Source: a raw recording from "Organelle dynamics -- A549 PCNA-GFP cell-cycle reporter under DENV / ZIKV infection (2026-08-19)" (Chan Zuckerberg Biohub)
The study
Live A549 human lung adenocarcinoma cells, endogenously tagged with PCNA-GFP, were left uninfected or infected with dengue or Zika virus at MOI 5 (70,000 cells seeded per well) and imaged in 3D on a combined label-free and light-sheet microscope. There are 25 fields per condition, one well each; fields of one well can overlap and are not independent replicates.

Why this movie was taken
It is one dengue field from this collection, made to follow the cell-cycle reporter with and without infection; it was not chosen for what it shows and may be uneventful. Left panel: fluorescence, white = PCNA, which reports DNA replication foci in S phase. Right panel: label-free phase of the same field, one plane. No channel reports which cells are infected. There are 67 frames, 30 min apart, from 5 h to 38 h after infection; virus was added before filming. Scale 0.227 µm per pixel. Fluorescence is a projection that may not span the cells' whole depth, shown at fixed contrast with gamma 0.55; the brightest parts can saturate. Bleaching, drift and focus are not corrected.

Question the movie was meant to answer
How do the PCNA signal and its pattern in nuclei, cell division, and cell shape and number behave over time in a dengue-exposed culture, and does anything differ from uninfected or Zika-exposed cells?

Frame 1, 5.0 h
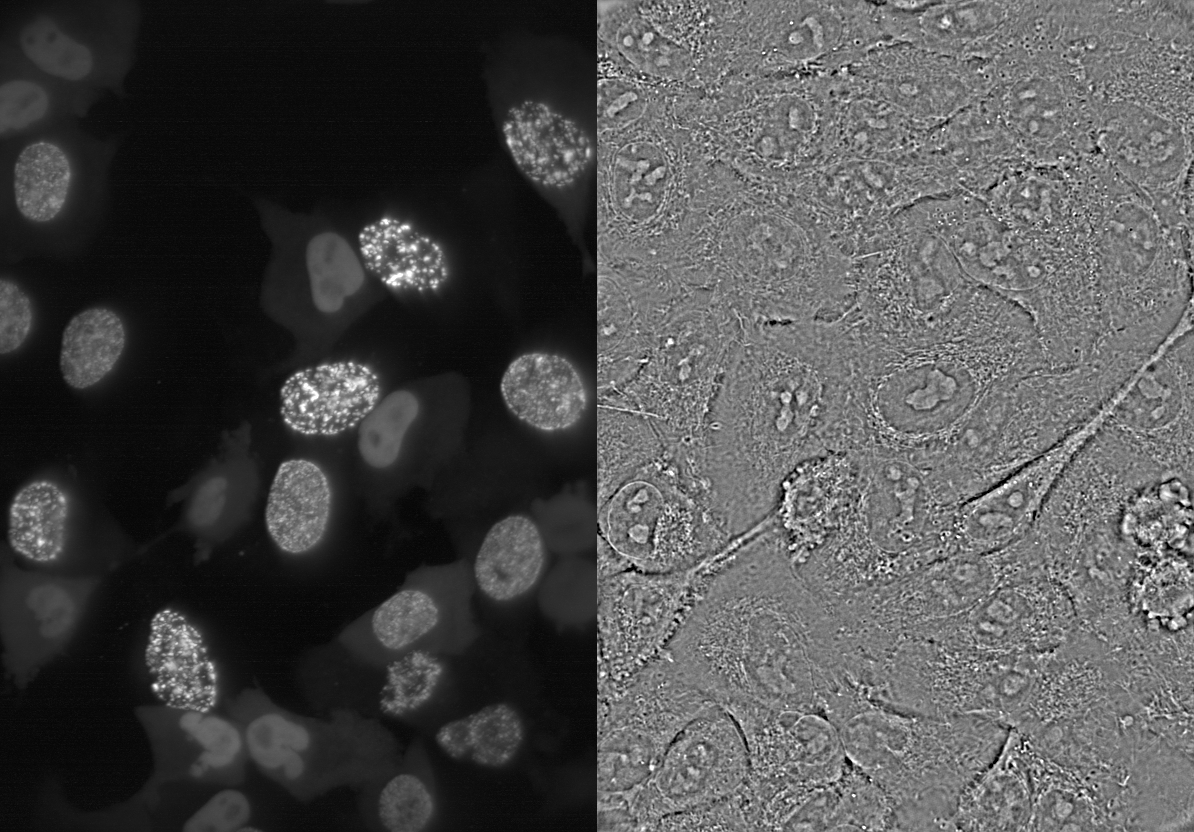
These A549 cells form an asynchronously cycling layer, with PCNA-GFP reporting each cell's position in the cycle. PCNA is the ring-shaped clamp that tethers DNA polymerases to the template. It is diffuse in the nucleus outside S phase and gathers at replication foci during it.

About half or more of the visible nuclei are replicating. Several carry a fine, dense speckle, as expected of early S, when euchromatin is copied. Others have coarse, bright foci, some joined into clumps, which fits mid-to-late S, when heterochromatin is copied. Dimmer, smooth nuclei with dark nucleolar gaps and PCNA in the cytoplasm are probably G1 or quiescent, though a single frame cannot exclude G2 for some. I see no metaphase figure.

Phase shows mostly flat, spread cells with prominent nucleoli, two with long processes, and a rounded, blebby pair at the right margin. The pair could be just-divided daughters or cells that are dying; one frame cannot tell.

Dengue is an RNA virus that replicates on ER membranes in the cytoplasm, so it does not need the host replication forks, but infection could still slow cycling, trigger interferon responses or kill cells. At 5 h, viral products are probably only beginning to accumulate. Nothing here marks infected cells, so this is effectively a baseline, and the blebby pair cannot be attributed to virus.

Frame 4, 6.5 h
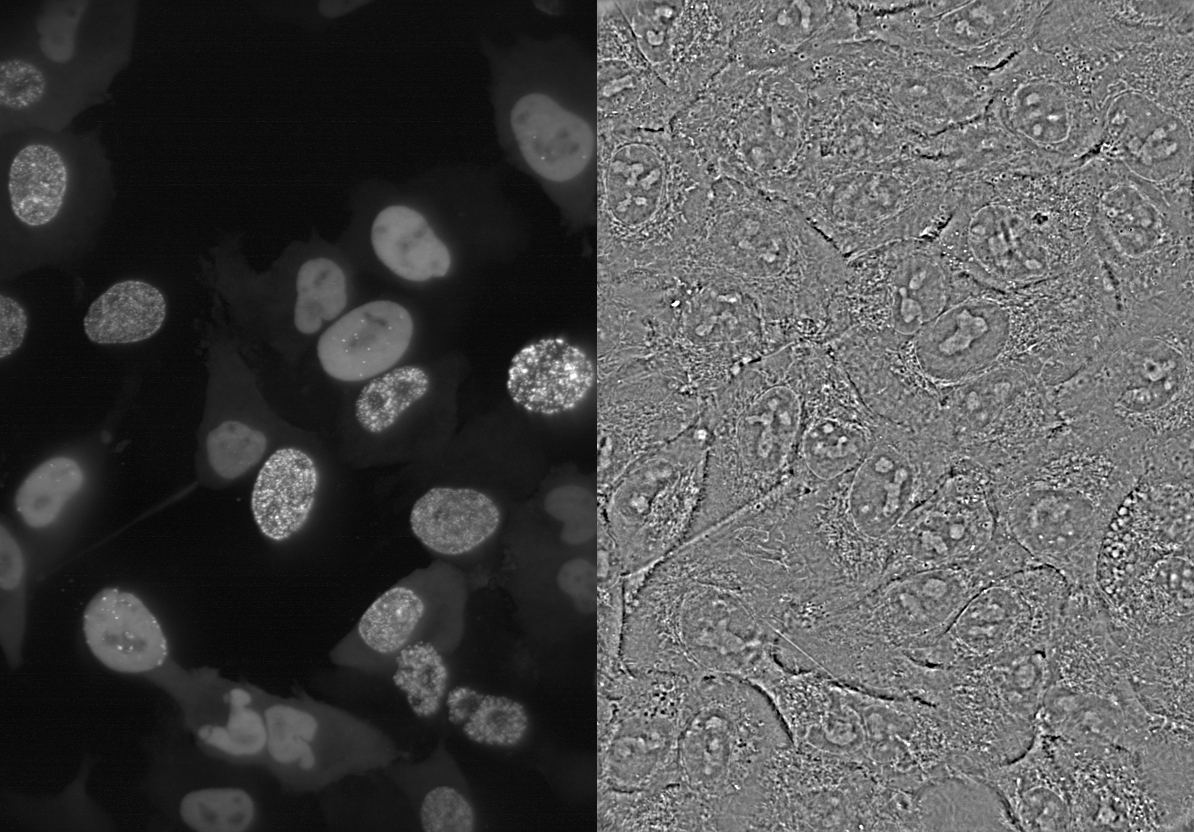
The cells keep cycling in both directions through S phase, with no arrest apparent. Five nuclei that held coarse, late-S foci release PCNA from chromatin and become smooth and bright, one by 5.5 h and the others by 6.0-6.5 h. Three still show a few small foci, probably the last regions to be copied, so these cells are finishing S and entering G2. The loss takes roughly one or two frames, as expected if clamps unload when the remaining forks terminate. Meanwhile two dim, smooth nuclei gain foci by 6.0 h, confirming that they were in G1, and an early-S nucleus near the right edge coarsens.

The blebby pair flattens by 6.0-6.5 h, with two dim nuclei there, so these are probably daughter cells respreading after division. The granular cell with a long process also spreads, and its small nucleus enlarges, consistent with G1. No infection effect is identifiable.

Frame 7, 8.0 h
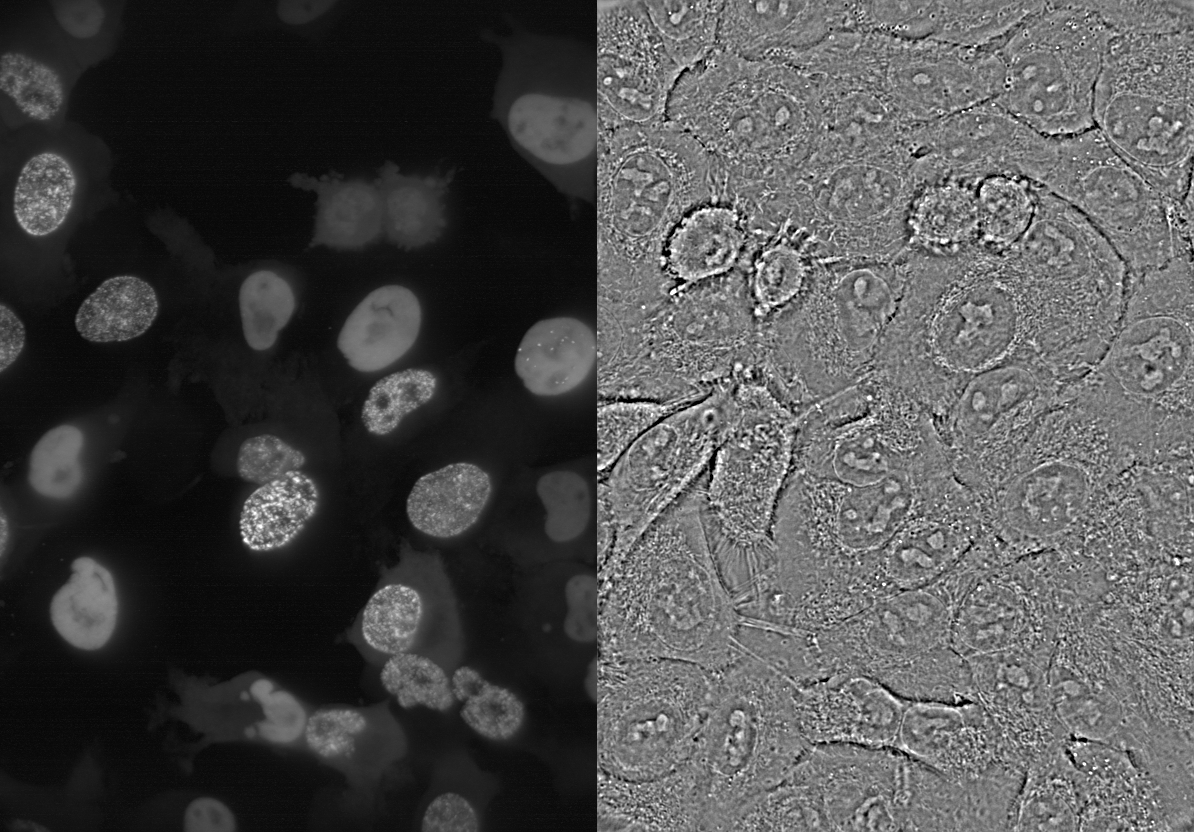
The culture passes through mitosis: a tagged cell with a smooth, bright nucleus at 6.5 h, now evidently G2, rounds up by 7.5 h with PCNA spread evenly through it, as expected after nuclear envelope breakdown. By 8.0 h it is two blebbing daughters, so it divided in about an hour.

S phase runs on alongside. The coarse late-S nucleus near the right edge unloads PCNA between 7.5 and 8.0 h, keeping a few dots, while two earlier G2 nuclei lose their last foci. The small nucleus of the cell with the long process gains foci from 7.0 h as the process withdraws, so it was in late G1. One of the two neighbouring lobed nuclei also enters S, the other does not.

Phase shows many nuclei without detectable PCNA, so the S-phase fraction covers tagged cells only. Two untagged rounded cells appear by 8.0 h, probably a division, though contraction is possible. Division continues; infection status remains unknown.

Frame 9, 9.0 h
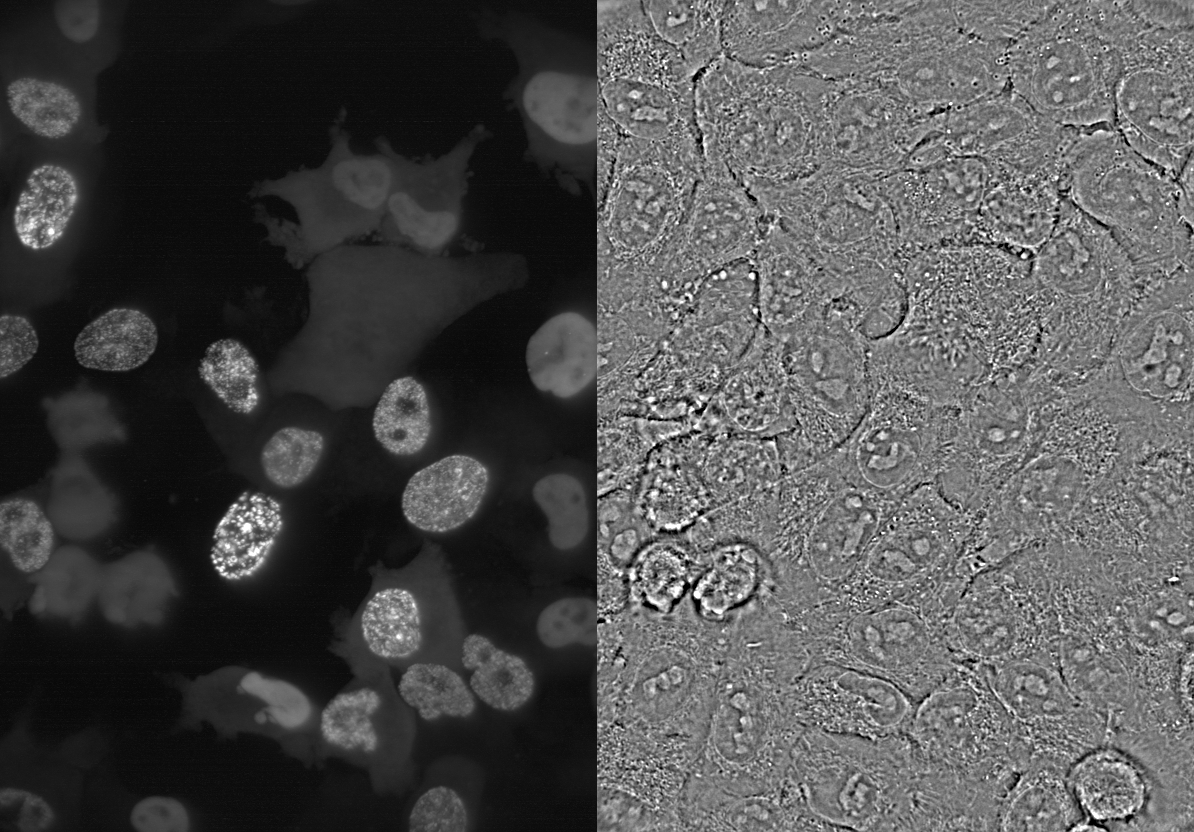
A burst of mitosis passes through the layer while other cells continue to replicate. Two adjoining tagged cells, smooth-nucleated and so apparently in G2 at 8.0 h, have both rounded by 8.5 h with PCNA spread through the whole cell. By 9.0 h each has become two daughters, so nuclear envelope breakdown through division takes an hour or less, with no sign of a mitotic block. A third G2 cell, at the centre, has just lost its nuclear boundary by 9.0 h. PCNA fills its still-spread cytoplasm, so breakdown precedes full rounding here, and its strand-like phase texture is probably condensed chromosomes.

The daughters of the earlier division flatten and concentrate PCNA in nuclei again, as expected once envelopes and nuclear import are restored. A neighbouring smooth nucleus gains foci between 8.5 and 9.0 h, placing it at S entry, while two S-phase nuclei coarsen further.

The untagged rounded pair also respreads, which favours division over injury. These cells still enter S and divide, but their infection status is unknown.

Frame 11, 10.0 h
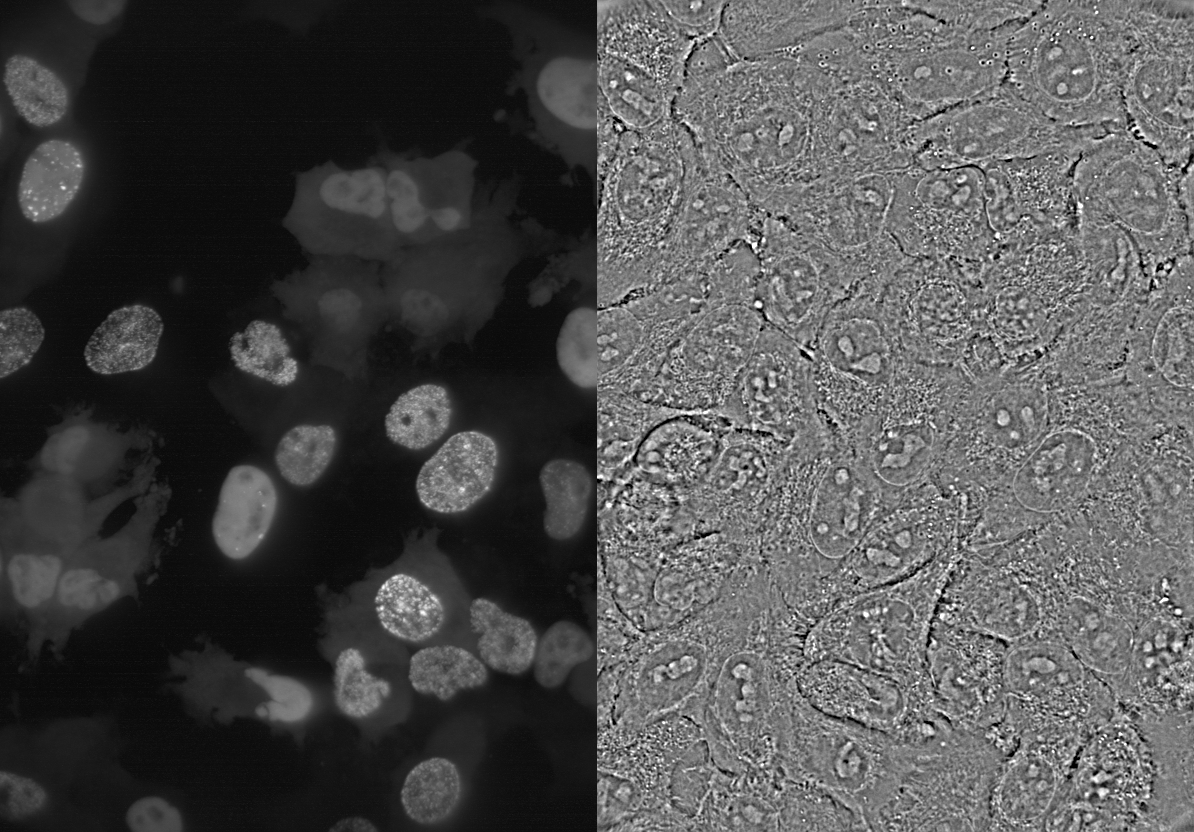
The central mitosis completes normally: the cell that had just lost its nuclear envelope at 9.0 h retracts into a two-lobed, blebbing figure by 9.5 h, then spreads as two daughters by 10.0 h. Faint PCNA is already concentrating in their new nuclei, so division and re-import together took about an hour. The four daughters from the neighbouring pair also flatten, and at least two show distinct nuclei. In the earlier upper pair, one daughter's nucleus has a small bud, possibly a mis-segregated chromosome or just a lobe. This is common in cancer lines and not evidence of infection.

Two coarse late-S nuclei finish replication. One gathers PCNA into fewer, larger, brighter foci at 9.5 h, presumably clustered heterochromatin forks; by 10.0 h both are smooth with only scattered dots. Most clamps therefore leave within 30 min, consistent with near-synchronous fork termination. The remaining speckled nuclei change little, as expected of the longer body of S phase. No arrest is apparent.

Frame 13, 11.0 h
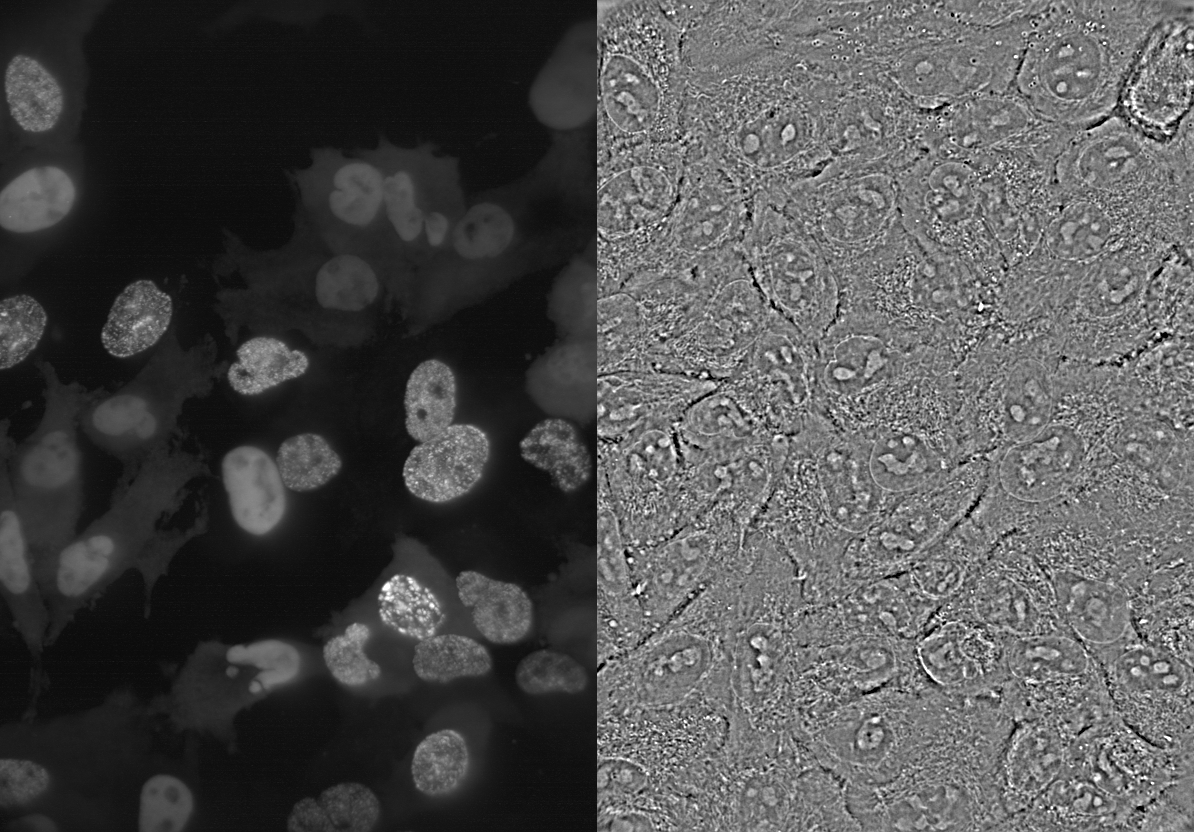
The layer keeps feeding cells through mitosis and S phase, with no sign of a block. Two smooth-nucleated, apparently G2 cells at the right margin have rounded by 10.5 h, with PCNA spread through the cell as expected after envelope breakdown. The lower one appears as two adjoining bodies by 11.0 h, probably daughters cut by the field edge. The upper one is still rounded, too briefly to call a delay. The daughters of the central division rebuild PCNA-filled nuclei and move apart.

Replication also advances. The coarsest nucleus gathers PCNA into fewer, larger clumps, consistent with late-S heterochromatin copying, while the dotted nucleus at upper left is smooth by 10.5 h and so has entered G2. One dim, smooth nucleus at lower right gains fine speckle, probably entering S.

The earlier nuclear bud now looks detached, favouring a micronucleus, though a thin bridge could be missed. The curved, non-replicating nucleus also has small PCNA-containing bodies beside it. Neither identifies infection.

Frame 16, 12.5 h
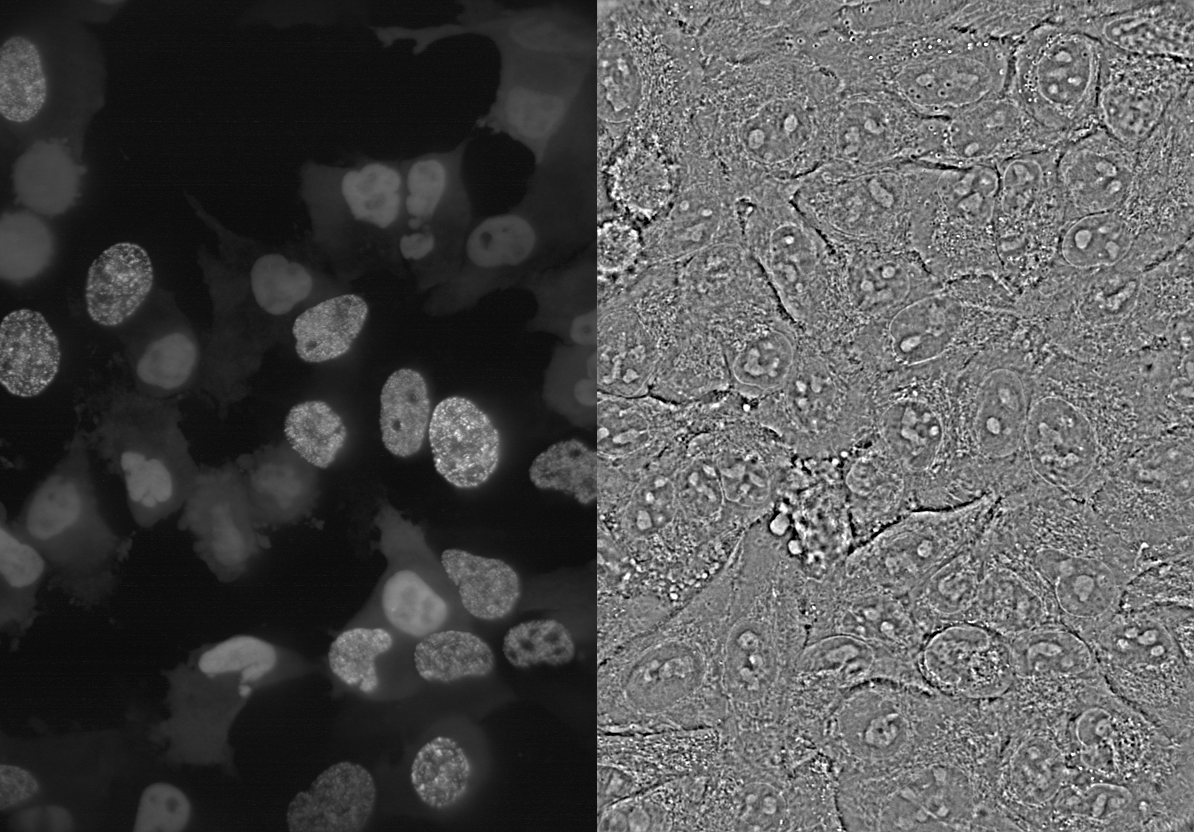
The layer delivers another round of mitosis, still without visible arrest. A central cell with a smooth, bright G2 nucleus at 11.0 h has lost its nuclear envelope by 11.5 h, with PCNA filling a retracting, angular cell. It is two daughters by 12.0 h, and by 12.5 h one is regathering PCNA into a nucleus while its sister still blebs.

At upper left, the smooth nucleus gives way to a rounded mitotic cell at 12.0 h and two daughters at 12.5 h. If this is the nucleus that lost its last dots by 10.5 h, its G2 lasted only about 1.5-2 h. The upper-right cell that was still rounded at 11.0 h is respreading with a nucleus by 12.0 h, so it was not stalled.

Behind them, the coarsest late-S nucleus condenses to a few large foci at 11.5 h and is smooth by 12.0 h, so it has probably entered G2. The nucleus beside the central division builds brighter speckle, advancing through S. The upper daughter's PCNA body lies apart from the main nucleus, which draws out a tapering tail toward it around 12.0 h. A micronucleus and a nuclear lobe on a thin neck both remain possible.

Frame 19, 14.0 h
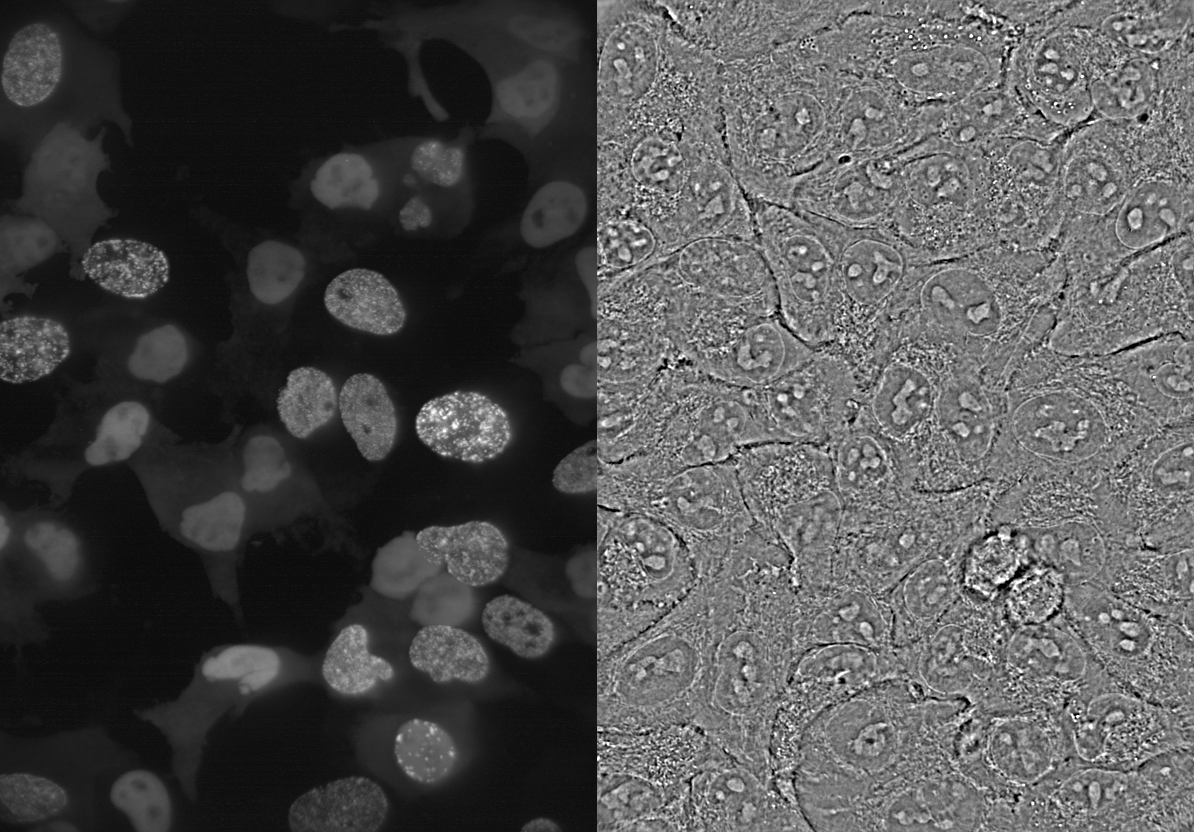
One of the upper daughters enters S phase, and the detached-looking PCNA body beside it enters at the same time. At 14.0 h both gain speckle, while the sister nucleus remains smooth, so the body contains chromatin and can load PCNA. Such tight timing is expected of a lobe joined to the nucleus by a thin neck, though a micronucleus with a working envelope could do the same. The sisters probably differ in G1 length.

Mitosis remains quick: the lower-central cell with a smooth, bright nucleus, apparently G2, is still spread at 13.0 h, fully rounded with PCNA dispersed by 13.5 h, and two daughters by 14.0 h. Both daughters of the preceding central division have distinct nuclei by 13.0 h, and the upper-left pair flattens too.

Replication advances in parallel. The bright right-central nucleus builds larger foci, and the upper-left nucleus gathers them partly at its rim, consistent with peripheral heterochromatin copying. The lowest coarse nucleus loses most foci between 13.5 and 14.0 h, so it is finishing S. No infection-linked arrest is apparent.

